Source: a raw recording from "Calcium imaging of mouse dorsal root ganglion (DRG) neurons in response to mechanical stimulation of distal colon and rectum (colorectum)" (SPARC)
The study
The authors keep the mouse colorectum, spinal nerves and T12 to S1 DRGs connected ex vivo in Krebs solution at 32–34°C. They stimulate the colorectum mechanically (distension, mucosal shear) and then chemically, while imaging a whole ganglion.

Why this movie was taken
It is one of many recordings made to characterise colorectal sensory neurons and map where they lie in the ganglia. It shows a T12 DRG of a male, 23.8 weeks, saline group. VGLUT2-Cre neurons express GCaMP6f, brighter when calcium rises. The stimulus, read from the file name, is probably graded distension (15 to 60 mmHg); onset times are not recorded. Top: widefield fluorescence, reduced in size. Bottom: the same field, aligned, showing each spot's rise over its baseline relative to its surroundings (black none, white 4%), lightly smoothed; field-wide changes are hidden, and focus shifts, movement or debris can light it up. Rings or crescents there when tissue shifts are probably dust. 175 frames, 0 to 34.8 s, one in 12 kept, so brief events can be missed. Scale not recorded. Only a small share of the neurons serve the colon; the recording was not chosen for its content and may be uneventful.

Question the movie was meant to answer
Do any neurons in this ganglion change their calcium signal during the recording, and if so where and when?

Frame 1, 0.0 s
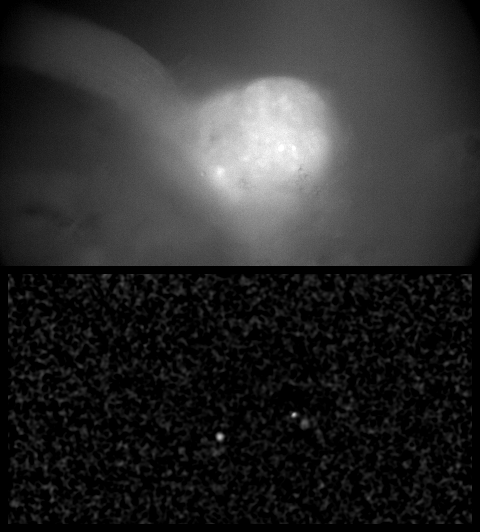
This T12 ganglion holds the cell bodies of sensory neurons, packed into a bulge on a nerve strand that runs in from one side; a second, out-of-focus tapering end probably continues the nerve or root. Each neuron's single axon splits, one branch reaching peripheral tissue and the other the spinal cord. In colonic afferents, stretch of the gut wall opens mechanosensitive channels at the endings. Spikes that travel back and invade the soma open voltage-gated calcium channels there, and GCaMP6f brightens. VGLUT2-Cre labels glutamatergic neurons, the great majority of DRG neurons, so the whole ganglion glows, while distension (the probable stimulus) should recruit only a few cells.

Most neurons sit at baseline now, and the map over them is only noise. One bright soma near the nerve-side lower margin is already above its own baseline, as is a small spot among bright somata across the ganglion. A fainter patch beside that spot lies close to dark debris, so it is less trustworthy. These cells may be spontaneously active or still clearing calcium from earlier firing, but bleaching of bright cells could also raise the first frame. Without a known onset, none of this can yet be tied to the colon.

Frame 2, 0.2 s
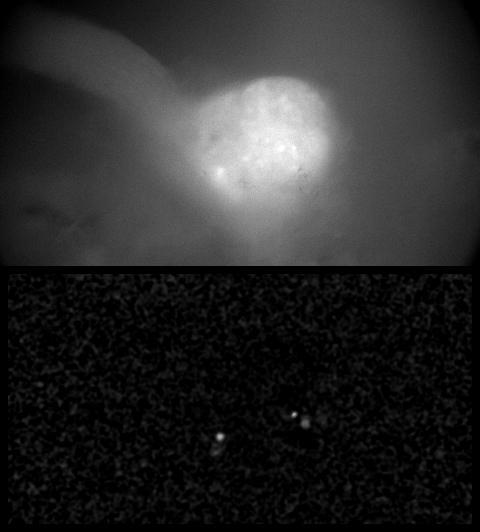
No neuron clearly starts or stops a calcium response in this fifth of a second. The nerve-side soma and the small spot across the ganglion both stay raised at about the same level, so they are not single-frame noise. GCaMP6f in a soma usually takes several hundred milliseconds or more to dim after a burst of spikes. A steady signal over 0.2 s therefore fits continued firing, slow calcium clearance or a bleaching offset equally well.

The patch beside the small spot also persists and is perhaps slightly stronger. A faint curved smear just below the nerve-side soma is about as bright as before. The somata and debris around it do not shift between the two frames, so displacement is an unlikely source; a neighbouring neuron, perhaps lying out of focus, is the likelier one, though its signal is weak. The rest of the ganglion stays at baseline, with no sign yet of a recruited group of afferents.

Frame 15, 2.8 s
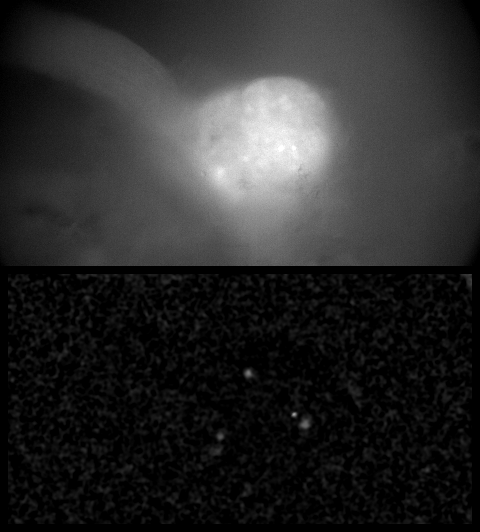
A third neuron, in the half of the ganglion away from the two earlier sites and slightly toward the nerve, begins a calcium rise. It is at baseline through 2.0 s, faint at 2.2–2.4 s and a clear, compact, soma-sized spot by 2.8 s. This onset over a few hundred milliseconds is what spikes invading a soma and opening its calcium channels would produce. It has no crescent or dark partner to suggest movement.

The nerve-side soma loses about two-thirds of its signal over 2.4 s, as expected if firing slowed and pumps cleared its calcium, though bleaching could contribute. The smear below it fills into a rounded patch, peaks near 1.4–1.6 s and then declines. That time course, opposite to the soma's, favours a neighbouring neuron's transient.

Across the ganglion, the small spot is a little weaker than at the start while the patch beside it strengthens, though debris still clouds that reading. These staggered changes do not yet look like one synchronous response to distension.

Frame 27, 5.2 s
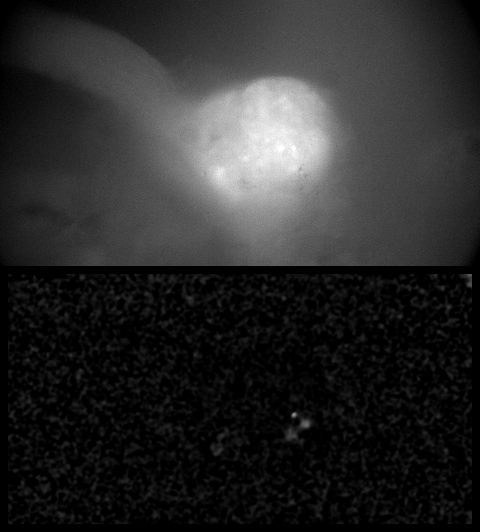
The third neuron completes a brief transient: its soma peaks at about 3.0 s, is down to a third of that by 3.6 s and reaches baseline by about 4.2 s, roughly 2 s after it first rose. In DRG somata GCaMP6f fluorescence usually returns to baseline 1–2 s after a spike (PMC6513768), so a few spikes suffice and sustained firing is unlikely. A rapidly adapting afferent or spontaneous firing would both fit.

The nerve-side soma brightens again to a second peak at 3.2–3.4 s, then fades most of the way to baseline by 5.2 s. Bleaching cannot produce that second rise, so renewed firing is plausible. The patch below it is weakest at 3.6–3.8 s, while the soma is bright, then returns from 4.4 s as a faint ring. The tissue stays in register meanwhile, so the two courses suggest a separate, perhaps out-of-focus neighbour; a ring would fit cytoplasmic GCaMP around a nucleus.

Across the ganglion, another patch emerges at 4.6–5.2 s below the persistent pair. It may be a newly active neuron, but it borders debris.

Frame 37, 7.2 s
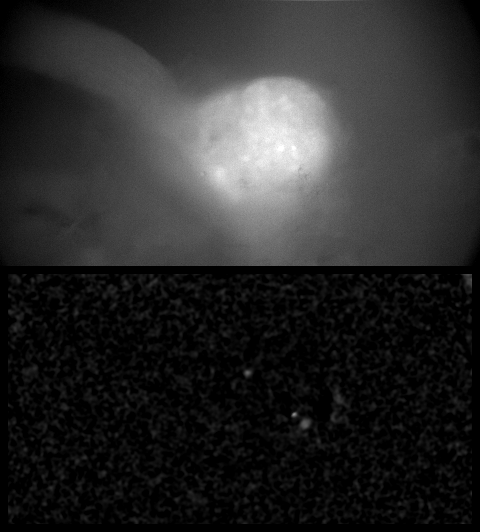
The third neuron, in the half of the ganglion away from the nerve-side soma, fires again. The same soma is at most faint at 6.2 s, clear at 6.6 s and still raised at 7.2 s. Two brief transients with full recovery between them, about 4 s apart, suggest that separate short bursts reload the soma with calcium. This fits intermittent firing better than one sustained response to stretch, though phasic colonic input remains possible.

The nerve-side soma returns to rest by about 6 s, and the ring below it weakens from 6.6 s to a trace by 7.2 s. Across the ganglion, the patch below the persistent pair also fades, while the small spot holds and the patch beside it stays strong and looks rounder. At 7.2 s an irregular band appears along the far margin beside a dark zone. The somata themselves stay in register to within a few hundredths of a soma width, so this is a local optical change at the edge, and calcium clearance remains the likelier reason for the losses.

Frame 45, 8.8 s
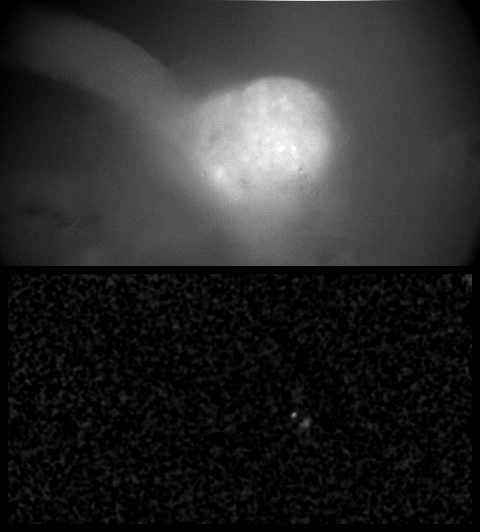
The third neuron finishes its second calcium transient. Its soma dips slightly at 7.2–7.4 s, climbs to a higher peak at 7.6 s, falls through 8.0–8.2 s and is close to baseline by 8.8 s. The event lasts a little under 3 s against about 2 s for the first, and its two steps suggest a second group of spikes arriving before pumps and buffers had cleared the calcium of the first. The band at the far margin is almost gone by 7.8 s, while this soma is still bright, making this cell the best candidate so far for a truly active neuron.

Across the ganglion, the small spot has lost about a quarter of its initial signal in a slow, steady decline. Slow clearance of earlier calcium, or firing that is gradually waning, fits this better than a fixed offset. The patch beside it persists, and a faint haze above the pair from 8.6 s is too weak to call a response. The nerve-side soma stays near baseline, so there is still no group recruitment.

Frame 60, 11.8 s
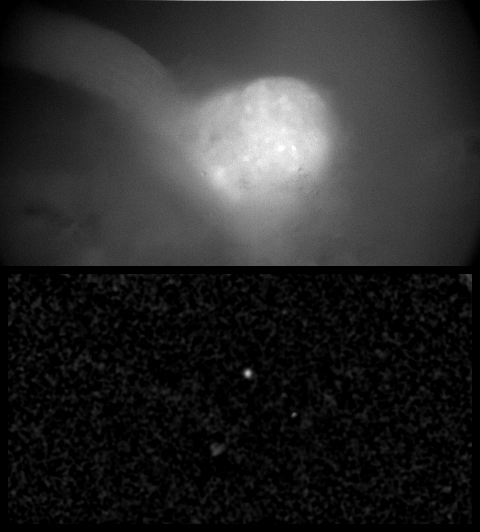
The third neuron, in the half of the ganglion away from the nerve-side soma, fires a third time. A compact, round, soma-sized signal, at baseline at 11.2 s, is already strong at 11.8 s at the same site. A rise this large within 0.6 s suggests a burst of spikes loading the soma faster than pumps and buffers can clear the calcium. Onsets now fall roughly 4 to 5 s apart. That loose repetition favours intermittent firing, either intrinsic or driven by periodic input from the gut, but three events cannot distinguish these.

The patch just below the nerve-side soma lights up again from about 9.4 s, peaks near 10.2 s and stays raised, while the soma itself stays dark at rest. The tissue holds its position, so an out-of-focus neighbour firing again fits, although the outline is irregular and the signal weak.

Across the ganglion, the patch beside the small spot falls to about a third of its strength by 10.4 s, while the spot itself declines only slowly. They are therefore separate sources. A new faint mark appears above the spot from about 10.6 s, too weak to read yet.

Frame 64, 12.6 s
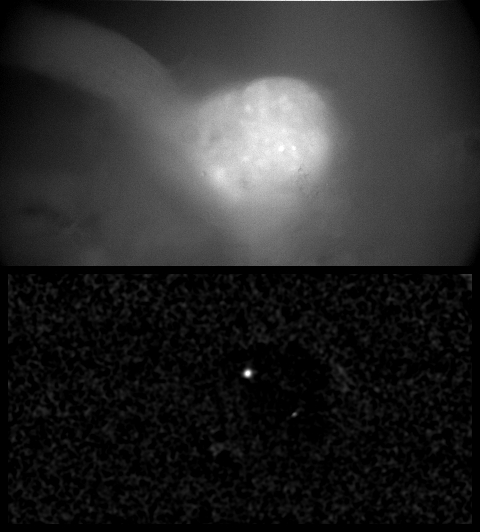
The third neuron is still taking in calcium or holding it high. Its soma brightens from 11.8 s through about 12.4 s and remains at or near the top of the map's range to 12.6 s, so a plateau cannot be told from a clipped further rise. This is its strongest transient so far. The continued climb probably means spikes kept arriving after the initial rise, opening calcium channels faster than pumps and buffers could offset them. Growing input from the gut or a longer intrinsic burst would both explain it.

From 12.4 s the far half of the ganglion dims by about 1% relative to the nerve-side half, while a faint band appears along the far margin. The somata there do not shift sideways, and so broad a dip, involving cells together, suggests passing shade or slight defocus, not inhibition of many neurons. The third neuron was already rising before this dip and stays compact, so its signal does not come from it.

The nerve-side patch weakens and spreads, well away from the dip, as a waning response would. The small spot across the ganglion persists, and no other neuron clearly joins.

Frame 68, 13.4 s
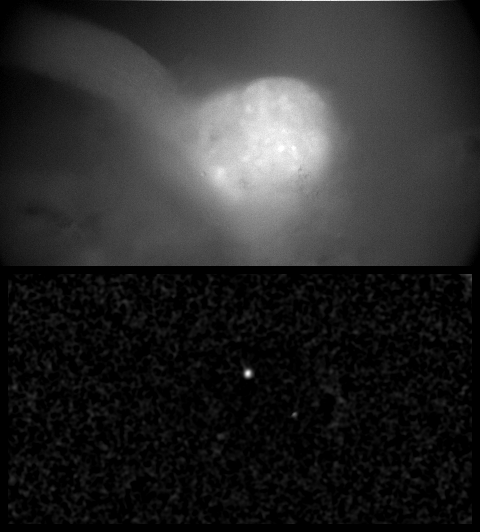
The third neuron still holds its calcium high but has begun to lose some. Its soma stays compact and near the top of the map's range to about 13.0 s, then its signal is about a sixth below its 12.4 s peak by 13.4 s. At least 1.6 s after this rise appeared, the soma is still brighter than in either earlier transient. Spikes probably arrived for longer or at a higher rate, and now slow, letting pumps and buffers gain ground. Clipping at the top of the map hides when the decline really began.

The dip across the far half of the ganglion recovers by about 13.0 s, together with the margin band. A reversal this quick and shared strengthens the optical reading. The third neuron stays bright throughout, so its signal does not depend on that dip. A weaker, different bright-and-dark pairing returns at the margin by 13.4 s.

The patch below the nerve-side soma sinks nearly to baseline. The soma itself, silent for some 7 s, begins to gain calcium from about 13.0 s and is a faint, compact spot by 13.4 s, so its response starts while the third neuron is still loaded. The small spot persists.

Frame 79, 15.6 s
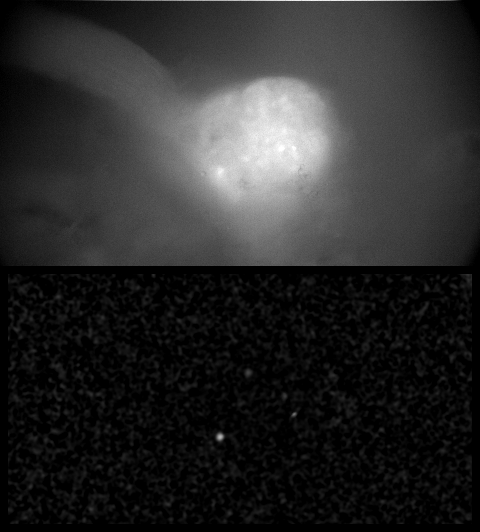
The third neuron takes in calcium once more and then clears it, while the nerve-side soma loads up. The third neuron re-brightens from 13.6 s to a second peak at 14.0–14.2 s, so a further volley of spikes probably interrupted the decline that had begun. From 14.4 s it fades smoothly to a faint trace by 15.6 s, and its soma also becomes less distinct in the fluorescence image. A smooth decline over about 1.5 s fits pumps and buffers removing calcium after firing slows or stops.

The nerve-side soma climbs from 13.4 s to a first peak at 14.4 s and then holds to 15.6 s. Its signal is compact, round and centred on the bright cell, unlike the irregular patch below it earlier, which makes renewed firing convincing. A streak at the far margin overlaps the rise but is gone by 14.8 s while the soma stays bright. The two neurons overlap but then run opposite courses, which suggests separate drive or different adaptation, not one synchronous response. The small spot persists; a faint mark above it is still weak.

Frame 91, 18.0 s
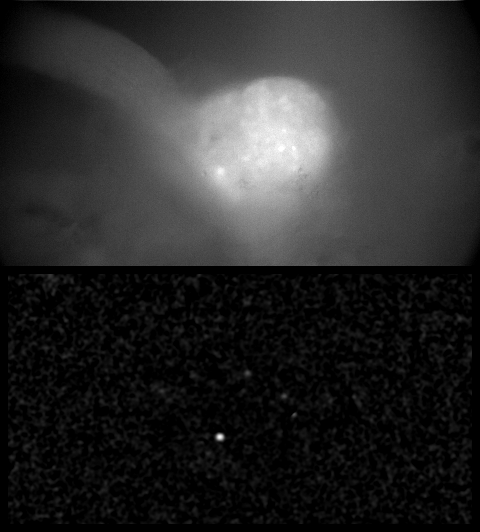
The nerve-side soma is still gaining calcium, more than 4 s after this rise began. Its signal climbs slowly from 15.6 s to about 17.0 s, then holds near the top of the map's range to 18.0 s, staying compact and centred on the bright cell. A slow ramp fits sustained firing in which each spike's calcium adds to what pumps have not yet removed. A slowly adapting afferent held under stretch would do this, but so would spontaneous tonic firing. Slow focus drift is less likely, because specks and somata nearby keep their contrast.

The third neuron fires twice more before it has fully recovered. Its soma peaks at 16.4 s and again at 17.4 s, each time about as high as in its first transient, then is fading at 18.0 s. These are probably two short volleys about 1 s apart, and the pair begins nearly 5 s after the previous event.

Across the ganglion, the mark above the small spot strengthens from 15.6 s, making a weakly active neuron more plausible. The small spot itself is now well under half its initial strength, so a fixed offset is unlikely.

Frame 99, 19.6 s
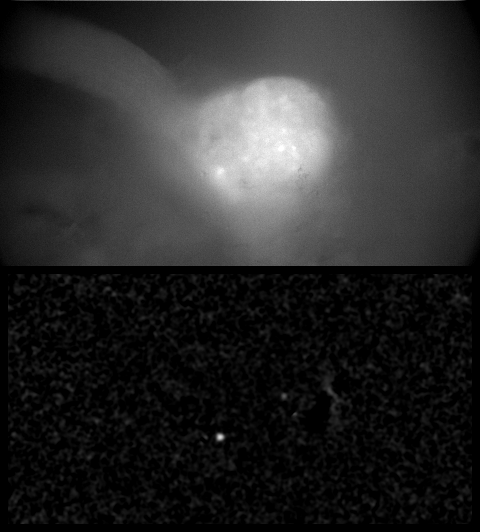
The nerve-side soma is still holding its calcium high, more than 6 s after this rise began, but is slowly losing some. It stays round and bright, yet its signal sinks by about 15% from 18.0 to 19.6 s. A plateau this long needs continuing calcium entry, probably from sustained firing, and the slow sag would fit a falling spike rate. It starts before anything changes at the far margin, so that change does not explain it.

The third neuron goes quiet: its signal fades to a faint trace by 18.6 s and into the noise by about 19.2 s, as calcium clearance after its last volley would produce. Its silence beside the other cell's plateau again argues against shared, synchronous drive.

Across the ganglion, the mark above the small spot persists as a compact patch over a bright soma, making modest neuronal activity more credible. The small spot has thinned to a crescent as it fades. The cell it lies on has not moved, so the crescent is probably what remains of a slowly declining signal, not a displaced edge. From 19.4 s a dark zone, then a bright band, marks another optical change at the margin, not recruitment.

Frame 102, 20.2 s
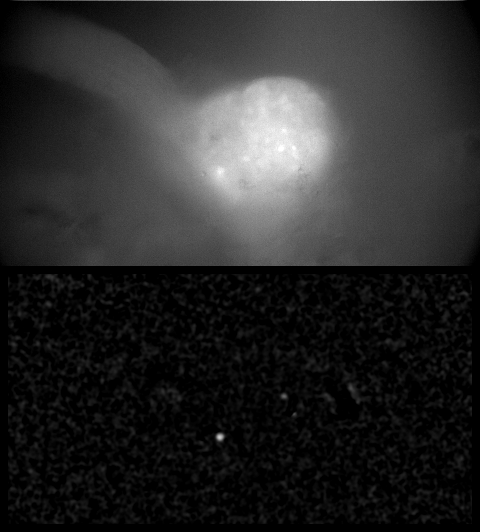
The nerve-side soma still holds its calcium high, about 7 s after this rise began. Its signal slips only a few percent to 20.2 s, continuing the gentle sag from its peak. Between 19.8 and 20.0 s the bright band and dark zone at the far margin largely collapse, and a shorter streak then forms farther out. The soma does not change with them, and its neighbours stay in place. Continued spiking, with calcium entry almost balancing extrusion, remains the likeliest cause.

Across the ganglion, the patch above the small crescent stays compact and about as bright through the same change, which supports a weakly active neuron. The crescent persists, fading slowly. The third neuron stays silent. A diffuse haze near the nerve-side edge from 20.0 s has no soma-like outline and probably lies outside the neurons, so no new neuron is clearly recruited.

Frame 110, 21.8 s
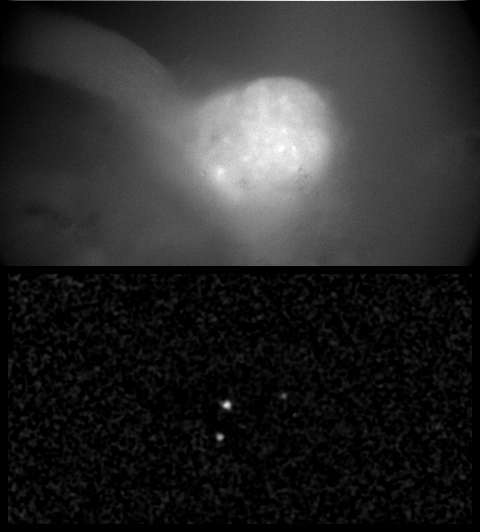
A soma on the nerve side of the ganglion's middle loads with calcium quickly, several cell widths inward from the nerve-side soma. It is at baseline through 21.2 s, clear by 21.6 s and the brightest cell on the map at 21.8 s. A burst of spikes opening calcium channels in the cell body would produce this compact rise within 0.6 s. The far-margin streak has largely faded by 21.2 s, before the rise, so tissue shift is an unlikely cause. It lies five or six soma widths from the third neuron and about as far from the nerve-side soma, so it is a separate, newly active neuron.

The nerve-side soma dims modestly from about 20.8 s but stays well above baseline, so its firing has probably slowed, letting pumps gain ground. Opposite trends in the two cells again argue against shared, synchronous drive. Across the ganglion, the patch holds its level and the crescent nearly disappears.

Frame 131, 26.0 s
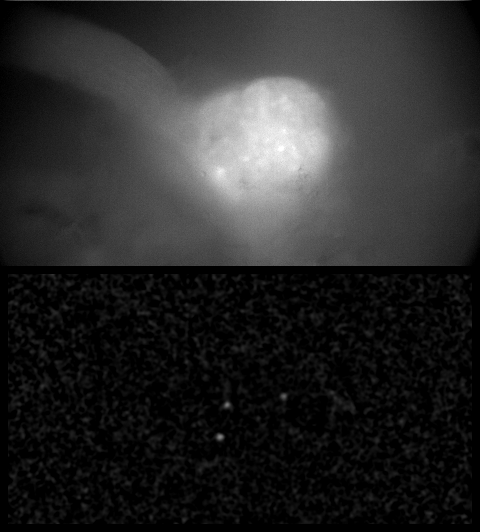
The middle soma on the nerve side completes most of a strong calcium transient of more than 4 s. It gains calcium past 21.8 s, sits near the top of the map's range at 22.4–23.2 s, falls to half by 24.8 s, recovers partly at 25.2 s and is down to about a third of its peak by 26.0 s. Sustained spiking, then a second, smaller burst before pumps and buffers gain ground, would explain this. A streak at the far margin appears at 26.0 s, but the somata keep their positions, so it does not account for the drop. The long, uneven course resembles the third neuron's strongest transient, which suggests that prolonged, multi-burst loading is a common mode of response here.

The nerve-side soma stays raised and compact, about 13 s after its rise began. It regains some strength at 22.4–23.2 s, then sinks again from about 25.4 s. Continued tonic firing that now wanes fits this. Across the ganglion, the weak patch strengthens a little while the crescent is lost. No wider group of neurons is recruited.

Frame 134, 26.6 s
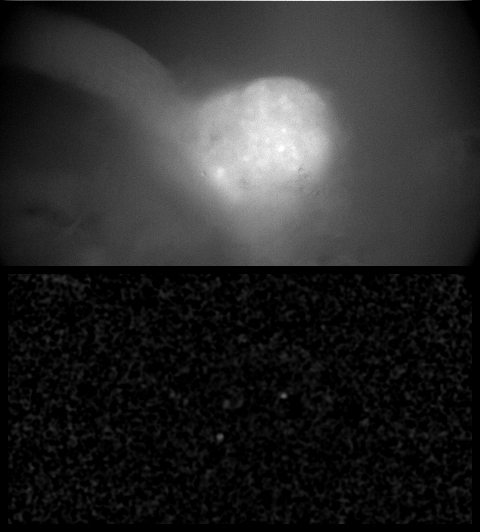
The middle soma on the nerve side now clears most of its remaining calcium. It fades through 26.2 and 26.4 s to a weak, slightly smeared trace at 26.6 s. The far-margin streak peaks at 26.2 s and is gone by 26.6 s, yet the soma does not recover as the margin settles. That favours pumps and buffers removing calcium once firing slows or stops.

The nerve-side soma stays compact and raised but loses about a third of its signal in these 0.6 s, continuing a decline that began near 25.4 s. After a plateau of some 12 s, its spike rate is probably falling below what is needed to balance extrusion. Across the ganglion, the patch persists unchanged. No new neuron is recruited.

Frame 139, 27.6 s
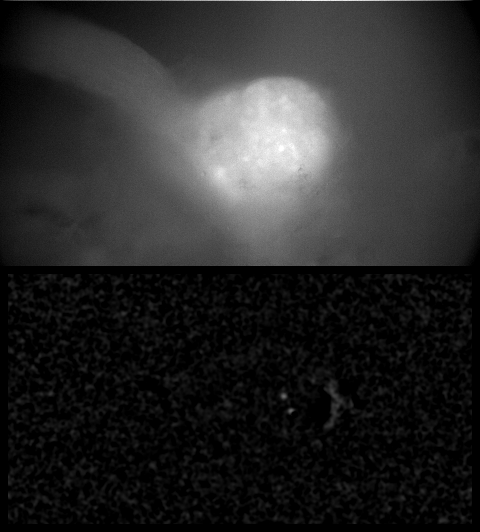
The nerve-side soma clears its long-held calcium, and a small neuron across the ganglion begins to load. The nerve-side soma's signal falls steadily from 66 to 19 on the map's 0–255 scale between 26.6 and 27.6 s, part of a smooth decline already 2 s old. That pace resembles its first fade and fits pumps and buffers working after firing stops. Its neighbours stay in place and in focus, so tonic firing remains the best reading of the plateau.

Next to where the crescent had faded, a compact signal appears from 26.8–27.0 s and more than doubles by 27.6 s. It is centred most of a soma width from the crescent's old site, at a place where the fluorescence image also brightens, so it is probably an adjoining neuron beginning to fire, not the old edge displaced. Its rise starts before the far-margin band and dark zone at 27.4 s.

The middle soma's residue, a faint broken ring at 26.8 s, is nearly lost by 27.2 s. The patch persists.

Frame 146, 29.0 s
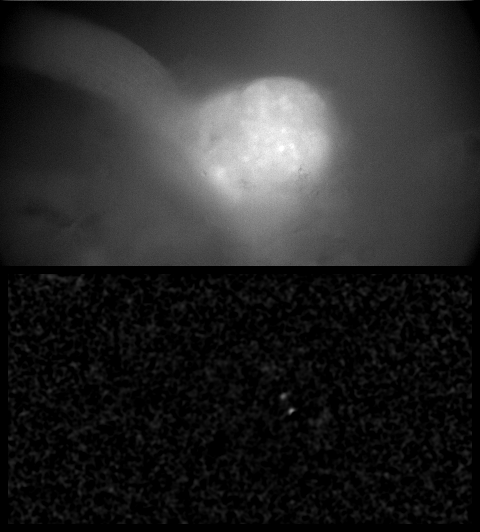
The small neuron beside the old crescent site completes a fast calcium rise. Its soma climbs to a peak at 28.2 s, about 1.4 s after it first appeared, then falls back to about 60% of that by 29.0 s. The fluorescence image shows a new bright cell body there, while the bright soma next to it stays exactly where it was, so this is firing and not displacement. The far-margin band fades over 27.8–28.4 s without taking the signal with it.

The nerve-side soma reaches rest by about 28.4 s and the middle neuron stays quiet. A dark spot on the map replaces the nerve-side soma's signal. In the fluorescence image the cell has returned to about its brightness during its earlier silence at 8–13 s, so this is probably ordinary resting calcium, read against a baseline raised by its own long response.

The patch beside the small neuron persists with little change, and no wider group of afferents is recruited.

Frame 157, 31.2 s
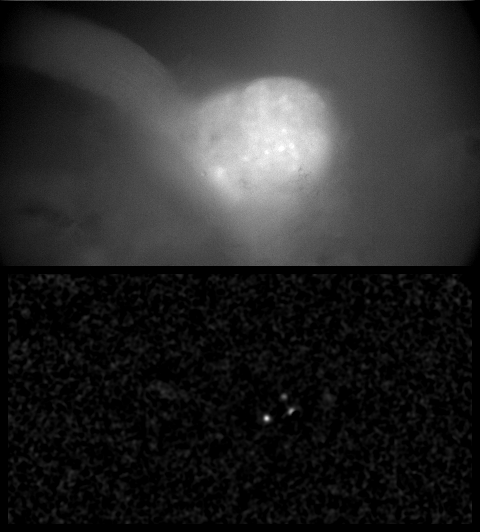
A second small neuron, about four cell widths from the first toward the nerve, loads with calcium. Its soma is faint at 29.6–29.8 s, clear by 30.2–30.4 s and still gaining to become the brightest cell on the map at 31.2 s, where it also stands out in the fluorescence image. A rise of over 1 s points to continuing spikes whose calcium entry outpaces pumps and buffers. The signal is round, with no dark partner, and begins without a far-margin band. It lies seven or eight soma widths from both the third neuron and the middle soma, so it is a different cell.

The small neuron beside the old crescent brightens again at 29.6 s and 30.6 s, each time after a partial fall, which suggests repeated short volleys. A thin curved tail joins it along the edge of its bright neighbour; a process or a cell rim could produce this. A faint, broad signal farther into the ganglion comes and goes around 29.6 s, too weak to call.

The nerve-side soma begins to brighten again at 31.2 s. The patch persists. Staggered rises in single neurons fit spontaneous firing or sparse colonic input, not group recruitment.

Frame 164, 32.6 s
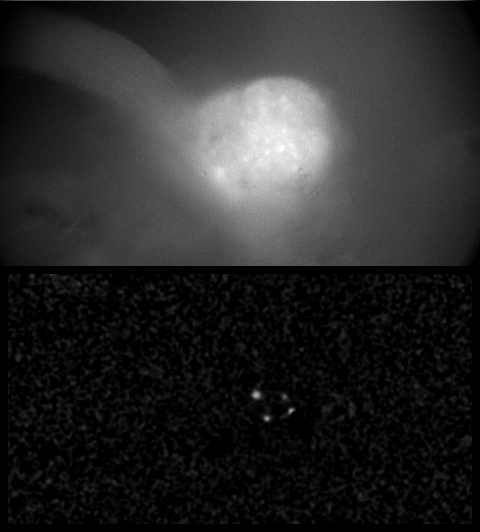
A larger soma near the middle of the ganglion, slightly toward the nerve from the second small neuron, now loads with calcium. It starts to show at 32.0 s, is clear at 32.2 s and keeps brightening to 32.6 s as a compact, round signal, as expected from a burst of spikes opening calcium channels in the cell body. It lies several soma widths from the middle soma and from the third neuron, so it is another newly active neuron.

The second small neuron passes its peak, dims to about half by 32.2 s and then brightens again to 32.6 s. A second volley of spikes probably arrives before pumps have finished clearing the first. The two somata start about 2 s apart, so their activity overlaps without being synchronous. Shared gut input with different thresholds or independent firing could both explain this.

The nerve-side soma gains a small transient, peaking at 31.4 s and fading by 32.6 s. It is about a third as large as its long response and is visible in the fluorescence image too, so a few spikes are likely. The neuron beside the old crescent and the patch both stay raised.

